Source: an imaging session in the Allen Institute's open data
# A waiting cell falls silent when a conditioned neuron fires: one session in mouse motor cortex

Near the top of one mouse's motor cortex, two neurons took turns for half an hour. One had been connected to a motor, so that its activity pulled a water spout towards the mouth. It ignored the tone that started each trial, usually stayed quiet for two or three seconds, and then burst. The other neuron was not connected to the motor. It often filled the wait with sustained activity and shut down as the burst began.

The second cell looks at first like a preparatory neuron, winding up to launch the first. Yet it was just as active when no burst followed, and the other recorded cells together gave almost no warning of a burst. The circuit seems to hold a waiting state and then leave it abruptly, about a second before the tongue meets the spout.

## The circuit and the task

The cells lay 125 µm deep in primary motor cortex, at the top of layer 2/3, in a four-month-old female mouse. Pyramidal cells in this layer excite one another, recruit local inhibition, and pass signals to the deeper neurons that reach the brainstem and spinal cord. The mouse carried the red calcium indicator jRGECO1a under the Thy1 promoter, which labels mainly pyramidal neurons (Dana and colleagues, 2018, PMC6181368). It had also been injected to label noradrenaline axons, but the signals here appear to come from cortical cell bodies.

Forty cells chosen by the experimenter were imaged about 19 times a second. Activity is given as the percentage rise in fluorescence above a cell's resting level, an indirect and slightly smeared measure of firing. Each signal also includes light from the surrounding mesh of axons and dendrites, the neuropil.

One cell, the conditioned cell, drove the spout whenever its brightness passed a threshold, with a lag of about 0.1 s. Nine steps, about 6 mm in all, brought the spout into position, and the next lick released water. The mouse had ten seconds from the tone. In other work, mice raise the activity of such a cell within tens of trials while most of its neighbours change little (Daie and colleagues, 2026 preprint, PMC12991118).

This mouse seemed to know the routine already. It succeeded on 11 of 13 trials in a short opening run, and typically licked within 0.11 s of the spout's arrival. The threshold was then lowered for a main run of 218 trials over 31 minutes, of which 185 were rewarded. The findings come from that run. Cell names describe behaviour in this session and are not established cell types.

## The conditioned cell bursts late, while the brain is still

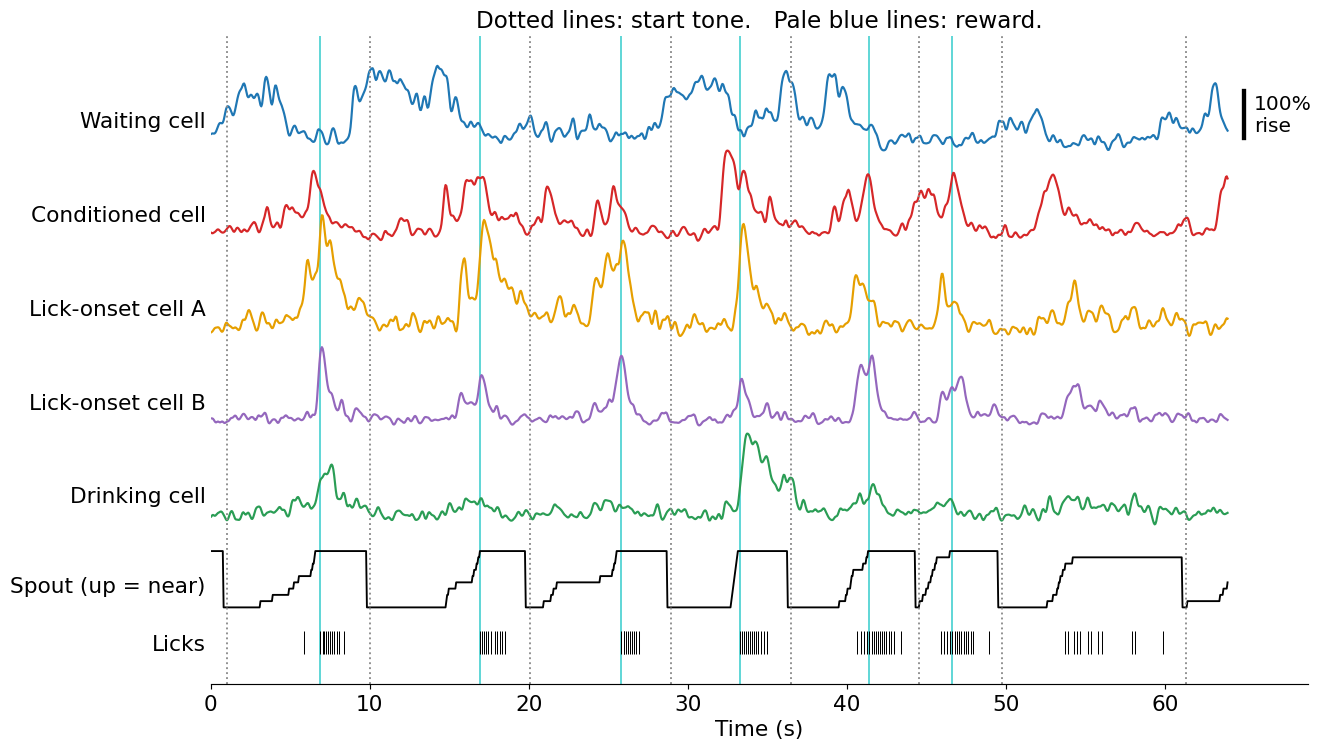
The figure shows five cells over seven consecutive trials, the last of them a miss. Activity tends to pass from the waiting cell to the conditioned cell, then to two cells that come on as licking starts, and sometimes to a cell that stays on during drinking.

The conditioned cell produced about 16 calcium events a minute, more than any other cell. A typical event raised its fluorescence by nearly 90% and lasted 0.7 s at half height. The tone and the withdrawal of the spout evoked no reliable response, though on a quarter of trials the cell was active within the first second. On 149 trials a burst rose cleanly out of at least 1.5 s of quiet. The first such burst began a median of 2.6 s after the tone, with the middle half spread from 1.7 to 4.1 s.

The spout took its next step 0.23 s after the burst began, the tongue touched it at 1.1 s, and water came at 1.6 s. Contact had to wait for the spout to come within reach, so the tongue may have set out earlier. On rewarded trials, 61% of the spout's travel fell in the last second before it arrived.

A mouse could solve this task by making a vigorous movement that happens to engage the cell. Such movements usually jostle the brain, and licking did so here. The burst did not. Sideways displacement of the tissue averaged 0.7 µm both just before a burst and as it began. It reached 1.7 µm only one to two seconds later, when the mouse was licking. The burst is therefore neither an artefact of tissue motion nor a result of licking the spout. An unrecorded movement of paw or whiskers could still accompany it.

The long and variable delay suggests that the burst is started internally. Any timing could run from the tone or from the previous reward, because the tone nearly always followed a reward by 3.1 s.

## The burst arrives with a wave of shared activity and little warning

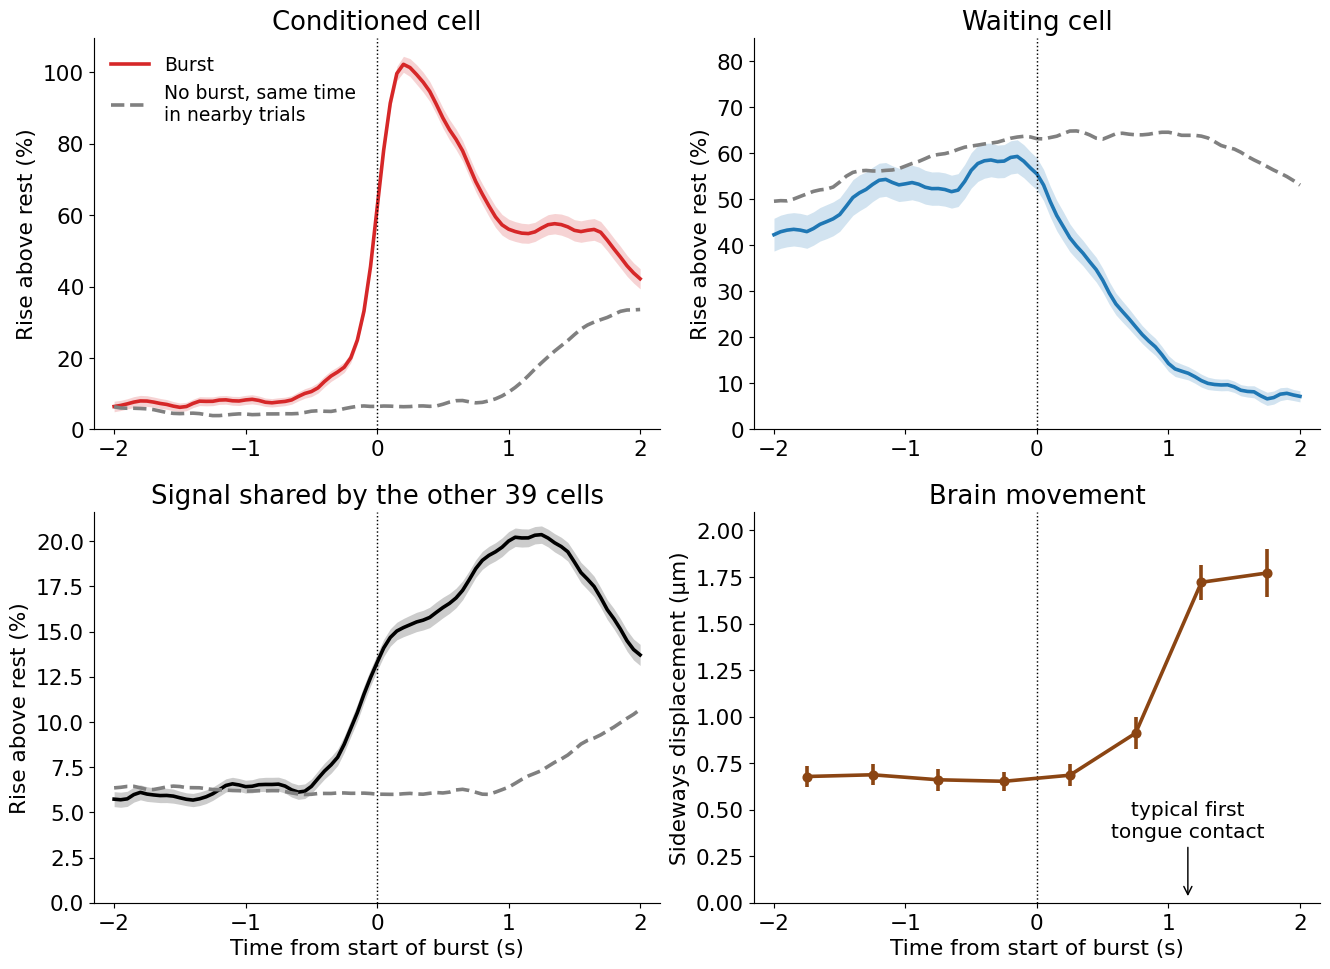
Here coloured and black lines follow the first clean burst of a trial. Dashed lines show the same moment in nearby trials when the conditioned cell stayed quiet for at least another second.

The conditioned cell did not act alone. The signal shared by the other 39 cells, taken as their median, climbed from 6% to about 15% in the half second or so around the start of the burst. It rose further, to 20%, as licking began. The early rise was not simply a reaction to the moving spout, since it was already present in 45 bursts where the spout had yet to move.

Much of this wave was diffuse. About 32 of the 39 cells brightened as the burst began, but only about nine rose reliably by more than the shared signal. Together the other cells predicted 45% of the variance in the conditioned cell's activity in held-out stretches of the session. The shared signal alone predicted 32%. That signal probably comes largely from neuropil, and so reflects many axons and dendrites becoming active at once.

The wave had almost no lead-up. On a scale where 0.5 is chance and 1 is perfect, the other cells distinguished a burst from continued waiting with a score of 0.87 at its onset. Their activity up to 0.3, 0.5 or 1 s beforehand scored only 0.5 to 0.6. Elapsed time and position in the session did better, at 0.65.

One explanation is that the conditioned cell responds strongly to an abrupt input which reaches the whole neighbourhood, perhaps from thalamus or other frontal areas. Local excitation could also ignite the wave. Any slow build-up may lie elsewhere, or in local cells that were not among these forty.

## One cell holds the wait and lets go at the burst

The waiting cell was unusual in how long it stayed on. Most cells made events lasting under a second. This one had 107 episodes longer than two seconds, and the longest lasted 13 s. It was near rest during drinking and began climbing about two seconds after reward, before the next tone. The start of the trial gave it a brief extra push. It was strongly active before about 60% of bursts and near rest before a quarter.

Its activity averaged 55% in the second before a burst and 24% between half a second and one second after. At that same later moment in trials without a burst, it stood at 64%. When it had been active beforehand, it fell on 95% of bursts, against about half of moments without one. The two cells were strongly active together only half as often as independent cells would be.

The fall began before any feedback from the spout. In the 45 bursts where the spout moved late, the waiting cell had already lost about 20 percentage points by the time of the first step. Steps that came without a full burst were followed by a smaller, unreliable dip.

Daie and colleagues describe neurons in this task that become active after reward and stay on until the next trial. They liken this to preparatory activity, since more of it preceded faster trials. The waiting cell has similar timing, though it carries on well into the trial. In the first two seconds of a trial it averaged 50% after a reward and 25% after a miss. That need not be a memory of the outcome, because misses were also followed by a pause half as long and by more activity in the conditioned cell.

More activity in the waiting cell did not bring the burst closer. It was about as active before bursts as at matched moments without one, 55% against 61%. High activity before the tone did not predict faster success. It also remained active through many misses, averaging 46%.

The cell therefore behaves more like a marker of waiting than like a ramp towards action. Whatever starts the burst may also recruit interneurons that silence it, or its own drive may be withdrawn at that moment. The recording cannot show whether it restrains the conditioned cell, and one neuron cannot overturn a result about whole populations.

## Two cells fire just ahead of the tongue

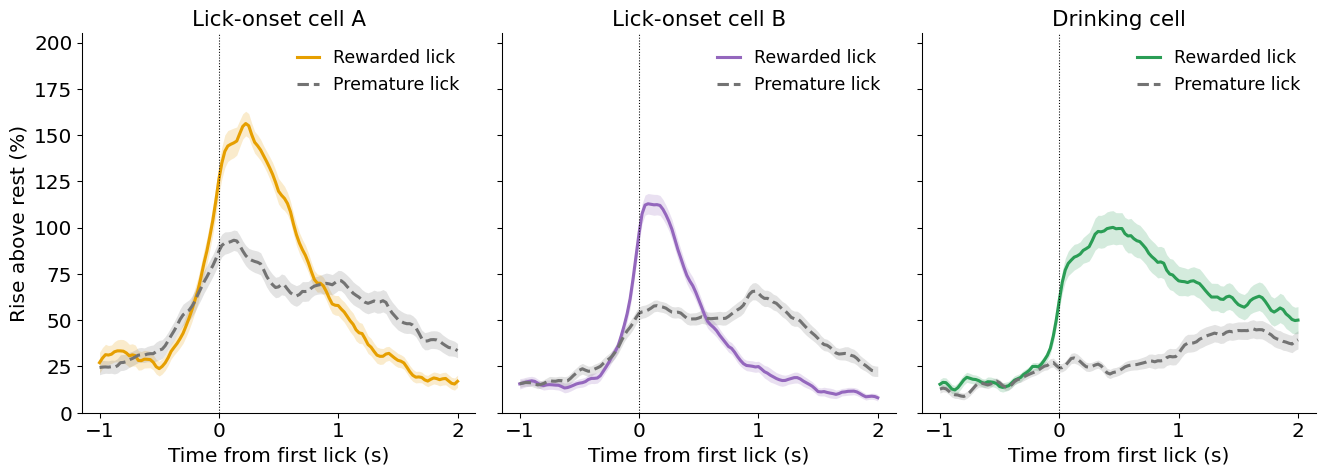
The figure compares licking bouts whose first lick earned water (56 bouts) with bouts that began too early, when the spout was within reach but not yet in position (93 bouts).

Two cells were as dependable as the conditioned cell, with events around 90% and 96% of rewards. They might be taken for reward cells, but both began rising about 0.2 s before the tongue touched the spout.

They followed the mouse's action more closely than the spout's arrival. On 20 trials the mouse was slow to lick, by about 0.3 s compared with its prompt trials. The cells' rise came about 0.2 s later too. Premature licks also engaged them, at about half strength: the two rose by 59 and 39 percentage points, against 115 and 89 for rewarded licks.

Their activity faded once drinking began. One second after reward the mouse was still licking six times a second, yet the cells had lost roughly 80% and 90% of their peak response. In 21 bouts where the mouse kept licking without water, they had lost only about 30% and 25%. They seem to accompany reaching for water more than drinking it. When reward came in the middle of a bout, cell B rose again, by 35 points, while cell A did not.

The pair was the most strongly correlated in the sample, at 0.71. Their frame-to-frame noise was nearly independent, so they are probably two neurons with common input. Their responses were no larger when the brain moved more.

Neurons in the tongue and jaw region of motor cortex encode lick direction and are needed for licking to the opposite side (Mayrhofer and colleagues, 2019, PMC6859494). These two, which may lie outside that region, could receive a copy of the command or take part in an accompanying movement of the face or paws. Their stronger response to rewarded licks may reflect a more committed movement, a closer spout or the delivery of water itself.

## One cell tracks how long the mouse will drink

Much of the sample went quiet once water arrived. Between one and two seconds after reward, 18 of the 40 cells were dimmer than during the wait, and only six were brighter. Some of that dimming may be neuropil.

The clearest exception was the drinking cell. It jumped by 69 percentage points at a rewarded first lick, against 13 at a premature one, and could stay active for two or three seconds. It was selective but erratic. Its average activity during drinking stayed below 20% on 28% of rewards and exceeded 80% on 37%, although the water valve opened for the same time on every trial.

The mouse made about 13 licks when the cell responded strongly and about 10 when it barely responded. The cell's activity in the first 0.7 s predicted how many licks were still to come after the first second, with a rank correlation of 0.46. Slow drift did not explain this, though allowing for earlier licking weakened it somewhat.

Its rise began at about the moment of contact, probably too early for taste, though the valve's click or the touch of water could contribute. A plausible guess is that it reflects a posture or vigour of drinking that the mouse adopts on only some trials.

## A few regular cells stand out from a changing cast

In the last second before reward, 35 of the 40 cells were reliably brighter than earlier in the wait. That suggests a dense response, but only 14 rose by more than the shared signal, and single trials were sparser than the average.

With the shared signal set aside, the median cell produced 4.4 clear events a minute, and cells ranged from about 1 to 15. A typical event rose by 68% and lasted 0.7 s. Events this large probably represent groups of spikes, so isolated spikes go uncounted. Among the unconditioned cells, the mean rate went from 3.7 a minute during the wait to 7.5 in the second before reward and 10.6 just after it. It fell to 3.2 during drinking.

About 11 of the 40 cells had an event around any one reward, where chance would give six. Only five did so on more than half of rewards, and the median cell took part in 19%. Because the cells were hand-picked, the surrounding cortex is probably sparser still.

Even so, the stage of the trial was widely represented. Half a second of activity from all 40 cells identified waiting, approach, first licks or drinking on 82% of held-out occasions, where chance is 25%. One random cell gave 39%, five gave 56% and twenty gave 75%. Five well-chosen cells gave 71%. Leaving out the conditioned cell cost only one point, and leaving out all five cells of the first figure still left 72%. Removing the shared signal cost only two points.

This pattern is what one would expect if a common input swept over cells that sit at different distances from their firing threshold. A few respond nearly every time, and the rest join in occasionally.

## The conditioned cell's gain came and went

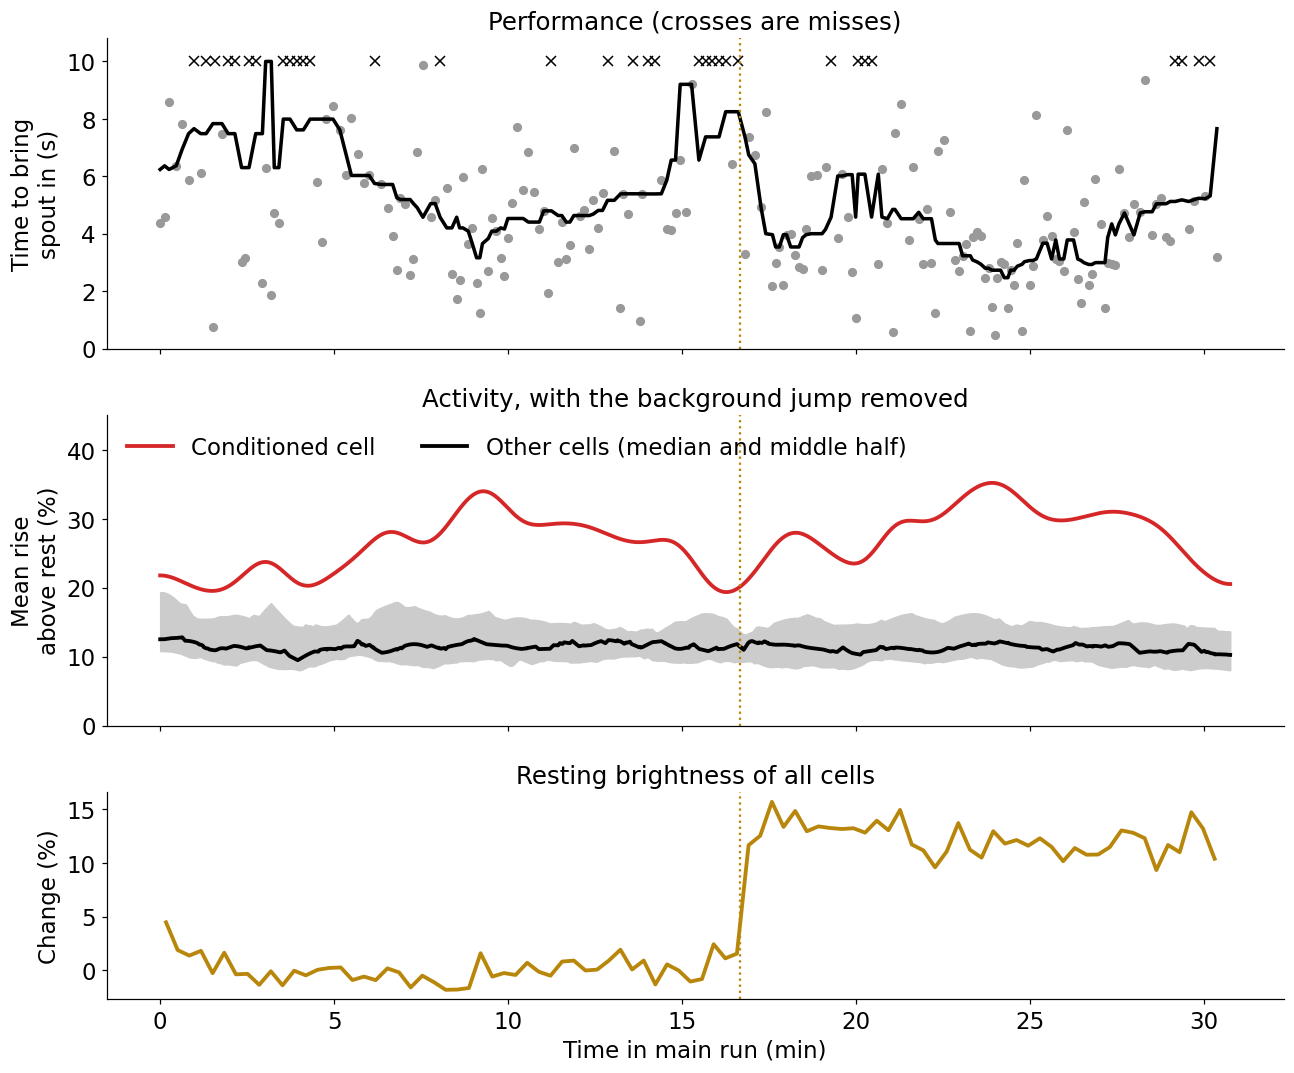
The mouse succeeded on 57% of the first 28 trials of the main run and on 85% of the next 84. The median time to bring the spout in fell from 7.7 to 5.2 s, counting misses as ten seconds. Over the same stretch the conditioned cell's mean activity rose from 21% to 27%. That was the largest gain among the 40 cells, or second or third with other dividing points, and the median of the others did not move.

This matches the selective increase reported for the task, but it is weak evidence of new learning. The gain was only just distinguishable from trial-to-trial variation. The cell had already averaged 27% in the opening run, so the climb may be recovery from a slump. Its activity also fell back to its starting level at about 16 minutes and again at the end, each time with a cluster of misses. A miss followed 42% of misses but only 10% of successes.

The second half held a surprise that was almost certainly not biological. Near 17 minutes, at the dotted line, all the cells brightened, typically by about 14%, and stayed that way. Dim and bright cells gained nearly the same absolute amount. Extra light would have added noise, but the noise did not rise, which suggests a shift in the detector's electronic baseline. Because the threshold was fixed, this lifted the conditioned cell closer to it. The added background supplied about a fifth of the above-threshold signal that drove the spout from then on.

The mouse's best stretch, 70 successes in a row at a median of 3.8 s, was therefore partly assisted. It was also partly earned, since the cell averaged 32% in that stretch with the added background removed. A gain that can vanish and return within minutes looks like a change in how often and how strongly the mouse calls on an existing pattern. This session does not demonstrate lasting synaptic change.

## What the session adds

In this one mouse, the neuron that controlled the spout was a strong participant in a broader change of local activity. As it burst, the surrounding tissue became active and a persistently active neighbour fell silent. The brain moved only about a second later, when other cells came on with licking.

The suggestion, still untested, is that the mouse earned its water by triggering a ready-made transition, and that performance depended on how readily it did so. Stimulating the waiting cell and others like it would help decide their role. If they prepare the burst, it should come sooner or stronger. If they hold the circuit in waiting, it should come later.

